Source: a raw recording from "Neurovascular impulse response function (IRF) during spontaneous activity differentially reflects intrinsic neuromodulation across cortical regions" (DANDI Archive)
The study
The authors image the dorsal cortex of awake, head-fixed mice during spontaneous activity and ask whether coupling between neuronal activity and haemodynamics depends on neuromodulation. Pupil, whisking and body movement track arousal.

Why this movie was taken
It is one resting-state recording of many, not chosen for its content, so it may be uneventful. A female Thy1-jRGECO1a mouse with a GRAB-ACh sensor is seen through windows over both hemispheres, anterior up (possibly rotated or mirrored). Left: population neuronal calcium. Middle: acetylcholine. Right: total haemoglobin (blood volume; dilating vessels brighten). Same field in each; grey is each pixel's clip median, brighter is more, black is outside the exposed cortex. Ranges: calcium -6.4 to +6.5% dF/F, GRAB -3.2 to +3.5% dF/F, haemoglobin -2.1 to +2.2 uM. 181 frames cover 54 s, 0.3 s apart; the middle and right panels are sampled every 0.6 s, with alternate frames interpolated. Spatially smoothed; single cells are not resolved. Fluorescence is haemoglobin-corrected, but vessel artefacts can remain; motion and bleaching are uncorrected. No scale bar, no stimulus. In 2 s means, movement is highest at 2-4, 8-10, 14-16 and 36-38 s; pupil is widest at 30-32 s (31%; recording median 26).

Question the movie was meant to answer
How do calcium, acetylcholine and blood volume vary across the cortex at rest, and how do they relate to one another and to behaviour?

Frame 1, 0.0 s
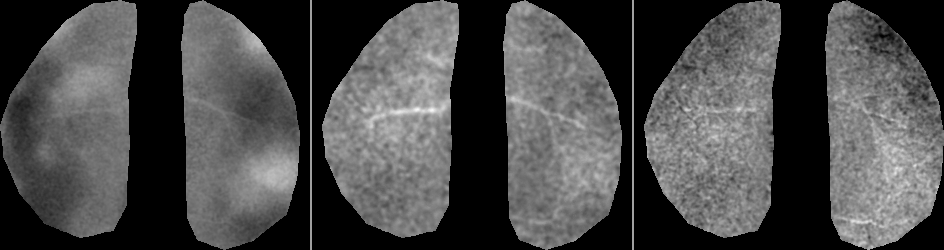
The dorsal cortex of this awake mouse is idling without a stimulus, and three linked processes are being read from it. Thy1-driven jRGECO1a reports calcium summed over the cell bodies and processes of many pyramidal neurons. GRAB-ACh reports extracellular acetylcholine, which is released mostly by basal forebrain axons and is known to rise with arousal and movement. Total haemoglobin reports blood volume: active neurons and their neighbours signal arterioles to dilate, typically a second or so later, while neuromodulators can also act on vessel tone. The recording asks whether these three vary together, and whether that depends on behavioural state.

At this moment pyramidal activity is patchy and unequal between hemispheres. A strong focus of calcium lies in posterolateral cortex of the right-hand hemisphere, a broader, weaker one in anteromedial cortex of the left, probably motor or somatosensory, while lateral cortex beside each is below its median. Acetylcholine is comparatively uniform and near its median; the sharp lines are vessels left by imperfect haemoglobin correction, not release sites. Blood volume is also near median, slightly higher posteriorly and lower at the anterior edge of the right-hand hemisphere, and does not copy the calcium foci. One frame cannot show lag, so coupling remains open.

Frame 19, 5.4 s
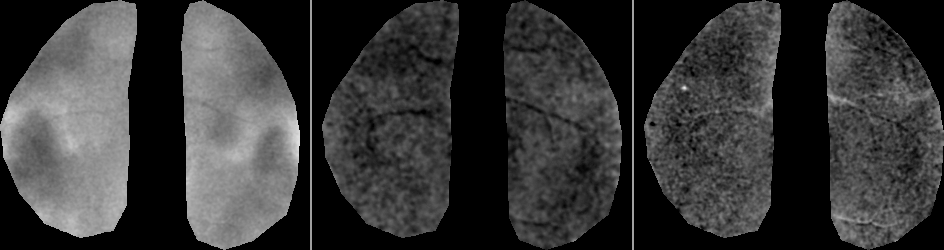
The two hemispheres now act as a pair: the asymmetry at 0.0 s was brief. By 0.9 s pyramidal populations fire in matching anterolateral foci. By 1.8 s calcium is strongest farther back along both lateral edges, and at 2.7 s it is broader and more medial. Callosal links or shared thalamic input could produce this symmetry. The medial rise falls in the 2-4 s movement period, so it may reflect motor and sensory activity. Calcium stays modestly raised until 3.9 s, then falls and partly recovers, leaving paired lateral troughs.

Blood volume rises at the anterolateral sites by 1.8-2.7 s, about a second after the calcium foci, as expected if those neurons dilated local arterioles. The broader calcium rise is followed by only a small, brief increase, about 0.4 uM across cortex at 3.6 s; haemoglobin is low almost everywhere by 5.4 s. Vasoconstriction by arousal systems is one possible reason.

Acetylcholine jumps at 3.0 s, during movement and just after the medial calcium peak. The right-hand hemisphere rises by about 1.6%, most anteromedially, while the left barely changes. Both sides then fall well below median by 5.4 s, after movement. A brief anterolateral GRAB patch at 1.8 s overlaps the blood rise and may be residual haemoglobin contamination.

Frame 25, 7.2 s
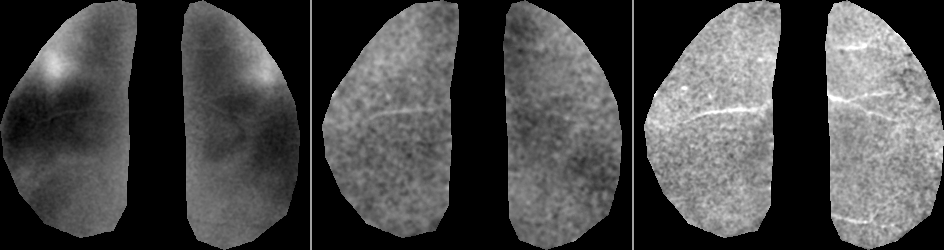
Pyramidal populations are switching rapidly between mirrored patterns in the two hemispheres, while blood volume rises more slowly and almost everywhere. Calcium foci appear in mid-lateral cortex at 5.7 s and anterolaterally at 6.0 s. At 6.6 s the lateral edges, probably lateral somatosensory cortex, are intensely active while medial cortex falls well below median; by 7.2 s those edges are low and the anterolateral pair has returned. Bursts this brief, outside the main movement periods, suggest internally generated activity shared through callosal or thalamic pathways.

Haemoglobin is already climbing by 6.0 s, before the lateral burst, so that burst cannot have started the dilation. It could follow the calcium recovery before 5.4 s, relaxation of arousal-related constriction, or slow vasomotion.

Acetylcholine stays low until about 6.6 s, then recovers toward median by 7.2 s, ahead of the 8-10 s movement period. The main vessel's flip from dark to bright in GRAB warns of some haemoglobin contamination, but haemoglobin rose earlier while GRAB stayed low, so contamination alone is an unlikely explanation.

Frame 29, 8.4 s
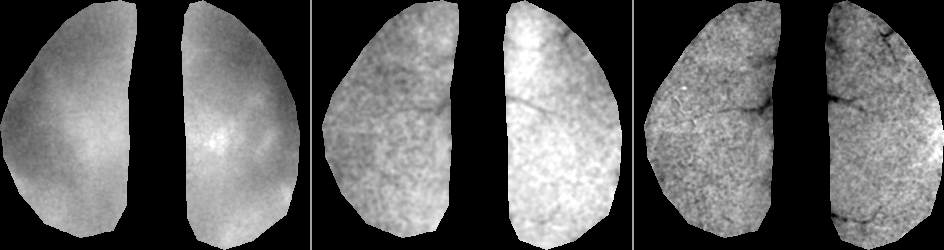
Cortex is moving toward a more aroused state as the 8-10 s movement period begins. Pyramidal populations keep alternating between mirrored patterns: anterolateral cortex drops into paired troughs at 7.5 s and fires again at 7.8 s with a more medial pair, then the lateral edges burst at 8.1 s. By 8.4 s calcium is broadly raised in medial and central cortex, while the lateral edges have fallen, resembling the medial rise during the first movement period.

Acetylcholine rises sharply between the measured samples at 7.8 and 8.4 s, probably from basal forebrain axons. The right-hand hemisphere rises more; unequal release or sensor expression could explain this. Blood volume falls over the same interval, most clearly near the midline and along vessels, consistent with arousal-related constriction, though brain motion could exaggerate so fast a change. The right-hand lateral edge stays high, perhaps dilated by the recent bursts. Vessels darken in GRAB as haemoglobin falls, so that artefact would oppose the widespread rise. The 0.6 s sampling cannot show which changed first.

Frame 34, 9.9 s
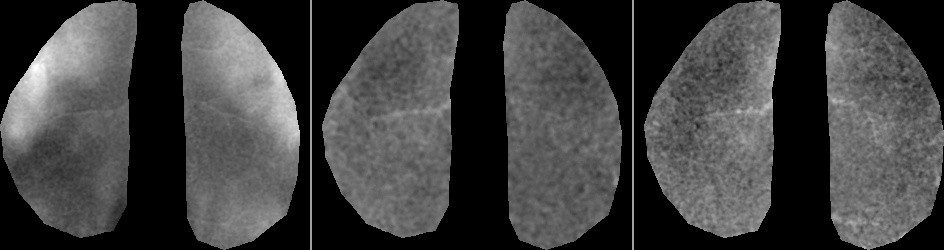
The brief high-acetylcholine state ends, and pyramidal populations then burst across anterolateral cortex. At 8.7 s calcium is still raised across medial and central cortex, with its peak in central cortex of the right-hand hemisphere. It flattens by 9.3 s and dips anterolaterally at 9.6 s. By 9.9 s both anterolateral sectors, probably somatosensory and motor cortex, are intensely active, while posterior cortex is low, especially in the left-hand hemisphere. The symmetry again suggests shared callosal or thalamic drive.

Acetylcholine drops from high at 9.0 s to about median by 9.6 s, so the burst begins as this signal is falling, not once it is deeply low. Reduced release, with cholinesterase clearing the transmitter, could explain the fall, but movement averages stay above their median beyond this point, so an end to movement is not shown.

Blood volume falls anterolaterally by 9.6 s, before the burst, with no rise following the 8.7 s focus; any dilation from the new burst should come later. Medial vessels flip from dark to bright as acetylcholine drops, so vessel filling or brain motion may exaggerate both steps, which weakens the 8.4 s constriction reading.

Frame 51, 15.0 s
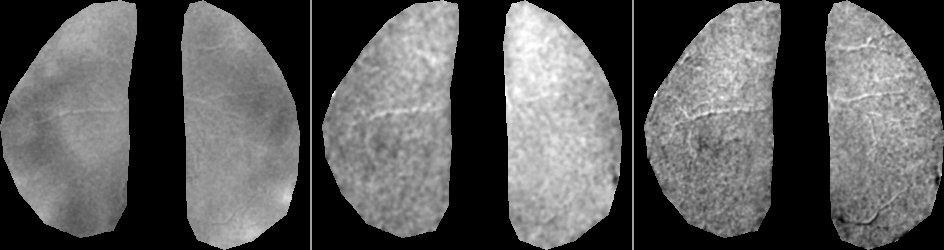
Acetylcholine and blood volume collapse together, then recover around two large pyramidal bursts. By 10.8 s the anterolateral burst has given way to deep paired troughs in central-lateral cortex, and both slower signals are low, most deeply anterolaterally. Reduced cholinergic release could explain the GRAB fall, but its overlap with the haemoglobin loss makes residual contamination plausible.

At 11.1 s anterolateral populations fire strongly in both hemispheres while medial and posterior cortex falls very low; within 0.3 s medial populations swing to about 4% above median. The same order repeats at 13.5 and 13.8 s, led by central-lateral cortex of the right-hand hemisphere. A network pause with rebound could produce it.

Acetylcholine jumps with each medial rebound, at 11.4 and 13.8 s, mainly in the right-hand hemisphere and while movement is above its median. Shared arousal could drive both signals, though a one-sided movement artefact is possible. By 15.0 s acetylcholine is high while calcium is nearly flat, so the two can separate.

Blood volume peaks across anterior cortex at 12.0-12.6 s and again at 14.4 s, about 0.6-1.5 s after the two bursts. Delayed dilation fits, although each rise is broader than the calcium foci.

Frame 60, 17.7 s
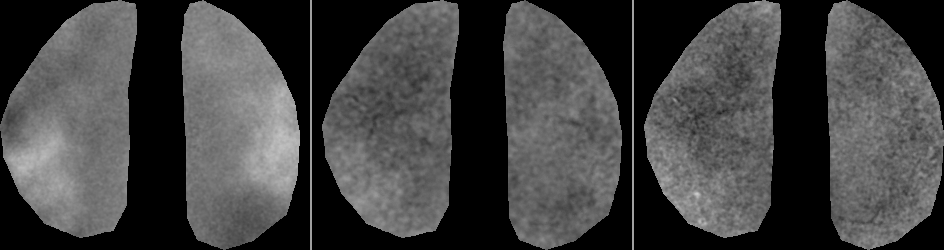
Pyramidal populations burst across sensorimotor cortex late in the 14-16 s movement period, then activity retreats laterally and posteriorly. The lateral edges recover from their 15.0 s troughs by 15.6 s. At 15.9 s calcium is raised almost everywhere, with compact foci in central and anterolateral cortex of the right-hand hemisphere, possibly limb and whisker somatosensory areas receiving movement feedback. The burst shrinks by 16.2 s, but the lateral edges stay active on both sides until about 17.1 s, leaving posterolateral activity by 17.4-17.7 s.

Acetylcholine has already dropped toward median by 15.6 s, recovers slightly on the right at 16.2-16.8 s and is back near median by 17.4 s, so the burst does not coincide with its peak.

Blood volume shows no broad rise by 17.7 s, although dilation would be expected by then after more than a second of raised lateral activity; only the lateral margins remain relatively higher. Opposing vasoconstriction is possible. Vessels flip dark and bright between 15.0 and 16.2 s, so motion or rapid vessel filling probably contaminates the fastest steps.

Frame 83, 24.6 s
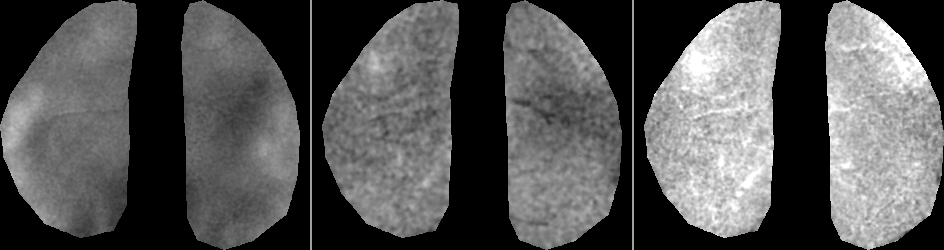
Pyramidal populations fire a strong burst, pause almost everywhere, and blood volume rises about a second after the burst, a clear sign of neurovascular coupling. Earlier, calcium falls widely at 18.3 s, and posterior cortex stays low through 19.2 s, deepest on the left. Paired mid-lateral foci appear at 20.1 s, then a modest medial rise at 20.4 s. At 23.1-23.4 s anterolateral foci ignite in both hemispheres while medial cortex rises; by 23.7 s calcium is intense across medial and posterior cortex, probably visual and retrosplenial. At 24.0 s it is about 4% below median over most of cortex, with only the anterolateral foci spared, and is largely back by 24.3 s. Withdrawal of shared thalamocortical or recurrent drive could cause so abrupt a pause.

Haemoglobin is raised only anterolaterally at 24.0 s, then by about 1.2 uM almost everywhere at 24.6 s, most at those foci. Local dilation fits, and the width of the rise matches the medial and posterior burst.

Acetylcholine is lowest at 18.6 s, jumps on the right with the 20.4 s medial rise, and is raised on both sides by 21.6 s, in and just after a moderately active movement period (20-22 s). It is falling through the 23.1-23.7 s burst and low by 24.0 s. The anterolateral GRAB patches may be residual contamination.

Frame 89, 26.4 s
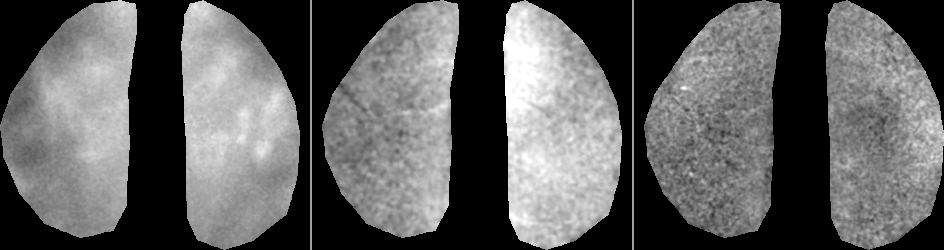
Pyramidal populations build in steps to the strongest lateral burst so far. After weak activity at 24.9-25.2 s, paired anterolateral, lateral and small medial foci appear at 25.5 s while posterior cortex is low. The right-hand lateral edge intensifies first, at 25.5-25.8 s; by 26.1 s both lateral sectors and anteromedial cortex are intensely active. By 26.4 s the burst leaves a broad medial rise and compact right-hand patches, perhaps somatosensory body or whisker representations.

Acetylcholine stays near median through 25.8 s, slightly higher on the left, then is high at 26.4 s, mostly in the right-hand hemisphere, together with the medial calcium rise and at the start of a moderately active movement period. Lateral calcium was already rising, so this burst does not follow a cholinergic peak. Shared arousal could drive both.

Blood volume falls centrally by 25.8 s, before the measured acetylcholine rise, more like earlier dilation ending than cholinergic constriction. The right-hand lateral margin stays relatively higher, possibly an early local response; most dilation from this burst should come later.

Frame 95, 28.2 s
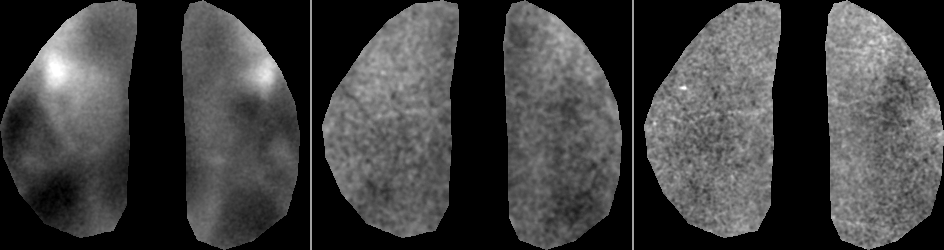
Blood volume now rises where the last burst was strongest, supporting the delayed dilation predicted at 26.4 s. Haemoglobin peaks by 27.0 s, about 0.9 s after the 26.1 s burst, in the right-hand lateral sector and left-hand anterolateral cortex, while calcium itself is nearly flat. It falls again by 27.6-28.2 s, leaving right-hand central-lateral cortex low. So brief a rise may combine arteriole dilation with vasomotion or motion, since vessels brighten in both haemoglobin and GRAB.

Pyramidal populations then reorganise quickly. Lateral troughs at 27.3 s become intense bursts at both lateral edges by 27.6 s; the right-hand one outlasts the left, which fades by 27.9 s as deep suppression appears beside it. By 28.2 s paired anterolateral foci fire, with lateral and posterior cortex low. Local inhibition or alternating thalamocortical drive could produce such switching.

Acetylcholine drops between 26.4 and 27.0 s, then below median in the right-hand hemisphere. These later bursts therefore need no high cholinergic level, as at 9.9 s.

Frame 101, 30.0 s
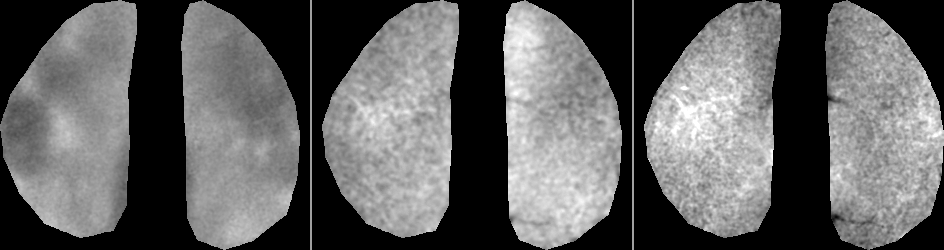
Cortex enters a higher-arousal state without strong movement: acetylcholine rises just before the widest pupil interval, 30-32 s. Pyramidal populations fire first, at the left-hand lateral edge at 28.8 s while acetylcholine is still low, then strongly along both lateral edges at 29.1 s. By 29.4 s the lateral burst is over and activity has moved to medial and posterior cortex on both sides; it then declines, leaving a left-hand lateral trough by 30.0 s. The cholinergic rise therefore did not trigger the first burst, though shared arousal drive remains possible.

Acetylcholine is high in the right-hand hemisphere by 29.4 s, together with the medial calcium rise, and raised on both sides by 30.0 s, probably through basal forebrain release. In other mice cortical acetylcholine also leads the pupil (PMC13251989). The left-hand central-lateral patch overlaps the haemoglobin rise and may be contamination.

Blood volume climbs from 29.4 s and is high in left-hand central-lateral cortex by 30.0 s, about a second after the burst, consistent with local arteriole dilation. The strong right-hand burst is followed by a rise of about 1 uM at its lateral margin and less elsewhere, while cortex along the anterior midline does not rise. Cholinergic or noradrenergic influences might oppose dilation there, although dark midline vessels suggest motion or venous changes too.

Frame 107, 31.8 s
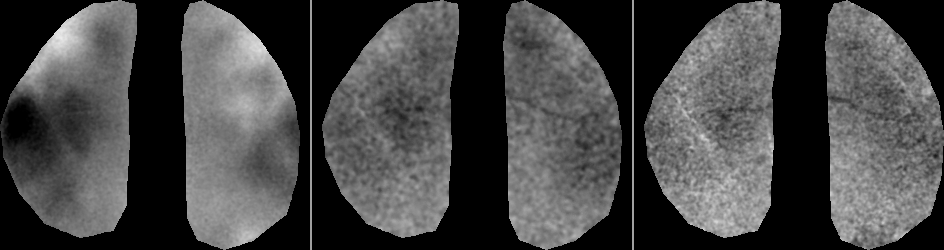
Pyramidal populations fall briefly quiet across nearly the whole cortex, then resume in patches while acetylcholine and blood volume decline. Calcium is nearly flat at 30.3 s, low almost everywhere at 30.6 s and deepest anterolaterally on both sides, then largely recovered by 30.9 s. Its regional pattern favours a synchronised pause like that at 24.0 s, perhaps a shared drop in thalamocortical drive, although bright vessels in all three signals make motion a possible contributor. Paired central-lateral troughs deepen by 31.5 s; by 31.8 s anterolateral cortex fires in both hemispheres beside a very deep left-hand lateral trough.

Acetylcholine is still high at 30.6 s, so the pause is not cholinergic withdrawal. It falls by 31.2 s and is below median by 31.8 s, within the widest-pupil interval; pupil probably follows arousal more slowly or reflects noradrenaline too.

Blood volume is raised by about 1 uM on both sides at 30.6 s, more on the left, then falls to about median by 31.8 s, and lower in parts of central cortex. Reduced neuronal drive or decaying dilation could explain this, but the overlapping central GRAB decrease may include residual contamination.

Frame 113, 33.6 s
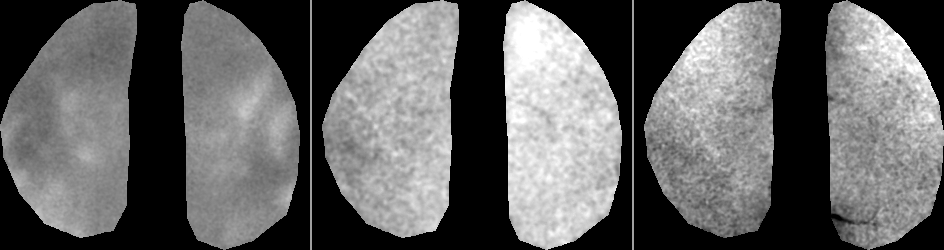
Acetylcholine swings from a deep low to one of its highest levels yet, again after a cortical burst rather than before it. Pyramidal populations fire in lateral patches by 32.4 s, then across anterior cortex and both lateral edges at 32.7 s while posterior cortex, especially on the left, falls deeply. By 33.0 s activity has shifted medially, leaving paired lateral troughs, and by 33.6 s only weak foci remain.

Acetylcholine is lowest at 32.4 s, raised on the right by 33.0 s and high on both sides by 33.6 s, strongest in right-hand anteromedial cortex. This probably reflects basal forebrain release; it spreads well beyond the haemoglobin rise, so contamination cannot explain it all. Body movement in 32-34 s averages nearly three times its recording median, so movement-linked arousal is a likely trigger. Pupil is already past its widest, so it does not track each cholinergic rise.

Blood volume becomes higher anteriorly than posteriorly, clearest by 33.6 s. Dilation after the 31.8 and 32.7 s anterior bursts fits, despite high acetylcholine. The transient dark vessels at 33.0 s may include motion.

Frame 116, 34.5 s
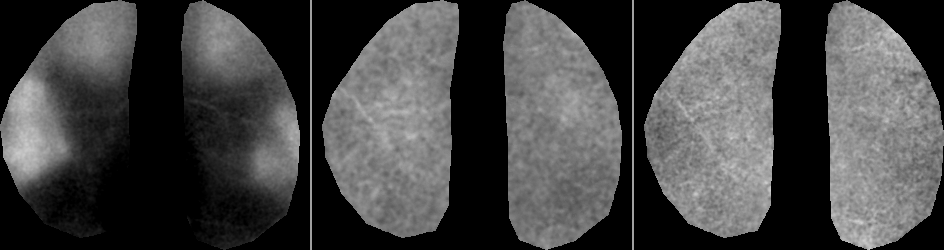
Pyramidal activity splits sharply: medial and posterior cortex, probably including retrosplenial and visual areas, falls very low in both hemispheres while lateral and anterior populations stay active. At 33.9 s there are only modest foci, at the left-hand lateral edge and in right-hand central-lateral cortex. Mirrored anterolateral troughs appear at 34.2 s, and within the next 0.3 s the pattern becomes raised anterior pairs and lateral sectors, stronger on the left, around the deep medial low. It resembles 6.6 s. Such matched regional boundaries suggest network-wide withdrawal of thalamocortical or recurrent drive, with lateral somatosensory cortex spared.

Acetylcholine is declining but still moderately raised on both sides at 34.2 s, the last measured sample before the deep low, so cholinergic withdrawal is not shown to come first; the pause at 30.6 s also came with acetylcholine high. A weak right-hand GRAB patch overlaps the calcium focus and may be local release or contamination.

Blood volume spreads from its anterior excess to about 0.7 uM above median across cortex by 34.2 s, probably dilation continuing after the anterior and medial activity of 32.7-33.0 s, then appears to fall. Any vascular response to this split should come later.

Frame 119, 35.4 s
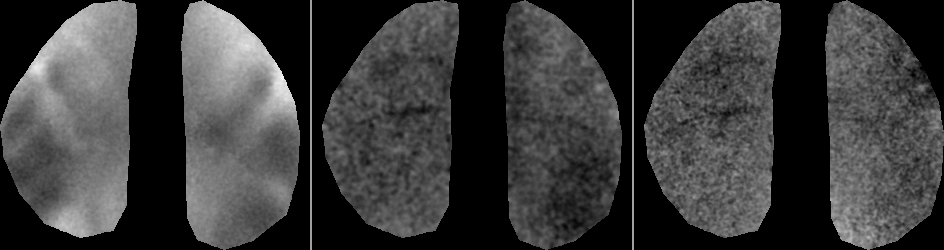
The deep medial and posterior low ends within 0.3 s, so it was a brief network pause rather than a lasting loss of drive. By 34.8 s medial populations are back near median in both hemispheres, and lateral activity has shrunk to small foci. Anteromedial pairs are raised at 35.1 s. By 35.4 s both anterolateral edges, probably sensorimotor cortex, fire strongly beside mirrored lateral troughs, again suggesting shared callosal or thalamic drive.

Acetylcholine sinks from near median at 34.8 s to low on both sides by 35.4 s, deepest in right-hand posterolateral cortex. Basal forebrain release has probably fallen, and the anterolateral burst again needs no high cholinergic level.

Blood volume falls too, mainly in left-hand anterior and central cortex, while right-hand posterior cortex stays relatively higher. This does not match the silenced region, and the left-hand lateral burst at 34.5 s brings no clear dilation after 0.9 s. Fading earlier dilation or vasomotion fits better. A vessel darkening in both GRAB and haemoglobin makes some contamination or motion likely.

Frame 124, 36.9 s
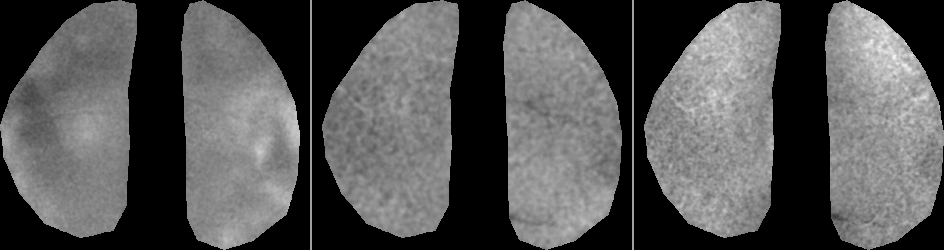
Movement is beginning (36-38 s), and blood volume and acetylcholine both recover while pyramidal activity breaks into brief regional foci. At 35.7 s mirrored central-medial foci, possibly limb or trunk sensorimotor areas, stand out between deep lateral troughs. By 36.0 s symmetry weakens: a moderate focus occupies left-hand anterior-central cortex, followed by a compact right-hand lateral focus at 36.3 s. Calcium is nearly flat by 36.6 s, then modest right-hand lateral patches return, possibly carrying movement feedback. No sustained broad calcium rise accompanies movement yet.

Haemoglobin climbs anteriorly on both sides by 36.6 s, about 1.2 s after the paired anterolateral burst and 0.6 s after the left-hand focus. Delayed arteriole dilation fits, although the rise is wider than either.

Acetylcholine remains low at 36.0 s and recovers from 36.6 s, probably through movement-related basal forebrain release, too late to have triggered these foci. Vessels darken sharply in both signals at 36.0 s, so motion or vessel emptying probably exaggerates the anterior GRAB low.

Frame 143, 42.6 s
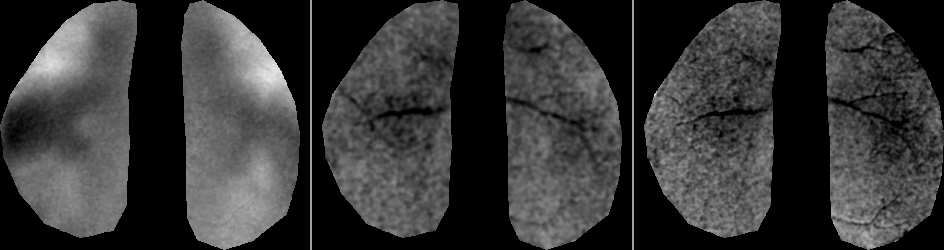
Movement first brings high acetylcholine with little pyramidal activation, then one of the widest bursts of the recording. By 37.8 s acetylcholine is high on both sides while calcium is nearly flat, and a blood-volume rise that had spread across cortex at 37.2 s has gone; fading dilation or arousal-related constriction could explain that loss. At 38.1-38.4 s the left-hand lateral edge fires strongly while posterior cortex falls very low, and central-medial populations are still low at 38.7 s. At 39.0 s calcium is raised almost everywhere, most intensely at the right-hand lateral edge, and falls within 0.3 s.

Acetylcholine, near median at 38.4 s, is raised again at 39.0 s and at 40.8 s, strongest in right-hand anteromedial cortex. The second rise has only a modest broad calcium increase.

Blood volume is low during the 39.0 s burst, then raised by 39.6-40.2 s, most at the lateral margins. This 0.6-1.2 s delay and place fit local dilation.

By 41.7 s mirrored central troughs form, and by 42.6 s both anterolateral sectors fire strongly beside a deep left-hand lateral trough. Acetylcholine and blood volume are then low together, so this burst needs no high cholinergic level. Dark vessels in both signals make shared contamination likely; any dilation from the burst should come later.

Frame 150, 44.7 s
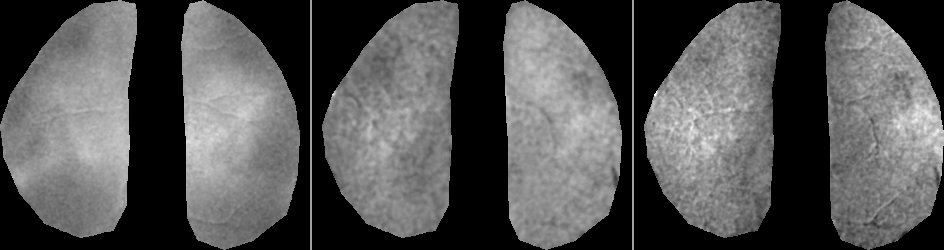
Blood volume now rises at sites matching a lateral pyramidal burst, another case of delayed local coupling. The anterolateral foci shrink by 42.9 s while the left-hand lateral trough deepens; within 0.3 s both lateral edges fire strongly, perhaps as rebound from inhibition or through a shared thalamocortical volley. Activity spreads centrally at 43.5 s and fades from 43.8 s, a right-hand central-lateral burst follows at 44.4 s, and by 44.7 s calcium is broadly raised medially on both sides.

Haemoglobin stays low centrally through 43.8 s, then is raised by 44.4 s in left-hand central-lateral cortex and at the right-hand lateral margin, about 1.2 s after the edge bursts began. Arteriole dilation fits. The earlier anterolateral burst leaves only a faint right-hand marginal rise, so the dilation expected at 42.6 s is weak.

Acetylcholine remains about 1% below median at 44.4 s, after both lateral bursts, and is only then beginning to rise, with the medial calcium increase. Its lateral patches overlap haemoglobin and may be contamination, but the right-hand anteromedial rise does not, favouring release.

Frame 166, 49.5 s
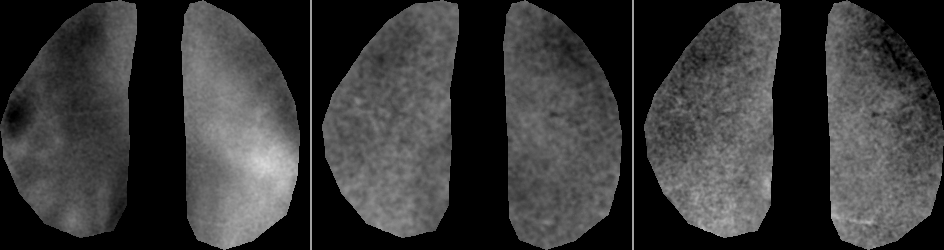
The hemispheres decouple strikingly at the end of two brief cholinergic surges. Acetylcholine is highest at 45.0 s, above all on the right, still high at 45.6 s, low by 47.4 s and high again by 48.0 s, strongest in right-hand anteromedial cortex. Pulsed basal forebrain release fits, and movement is well above its median around both surges.

Pyramidal activity is broadly raised medially at 45.0-45.3 s, shifts to left-hand anterolateral cortex at 45.6 s and to weak lateral and posterolateral foci at 46.2 s, then drops widely by 47.1 s, sparing a small right-hand posterolateral focus. Medial populations rebound in both hemispheres at 47.4 s, before the second surge is measured, and calcium stays broadly raised through it. By 49.5 s right-hand posterolateral populations fire strongly while the left hemisphere is depressed, with a very deep lateral trough. Mirrored activity is therefore not obligatory; unilateral thalamic drive or interhemispheric inhibition could explain this.

Blood volume falls by 46.8 s, then rises in central-medial cortex on both sides by 48.6 s, 1.2 s after the medial rebound, consistent with local dilation. It is low anterolaterally on both sides by 49.5 s, so it does not follow the hemispheric split. Large midline vessels darken abruptly at 48.0 s and recover within 0.6 s, too brief for arteriolar constriction; venous emptying or motion is likelier.

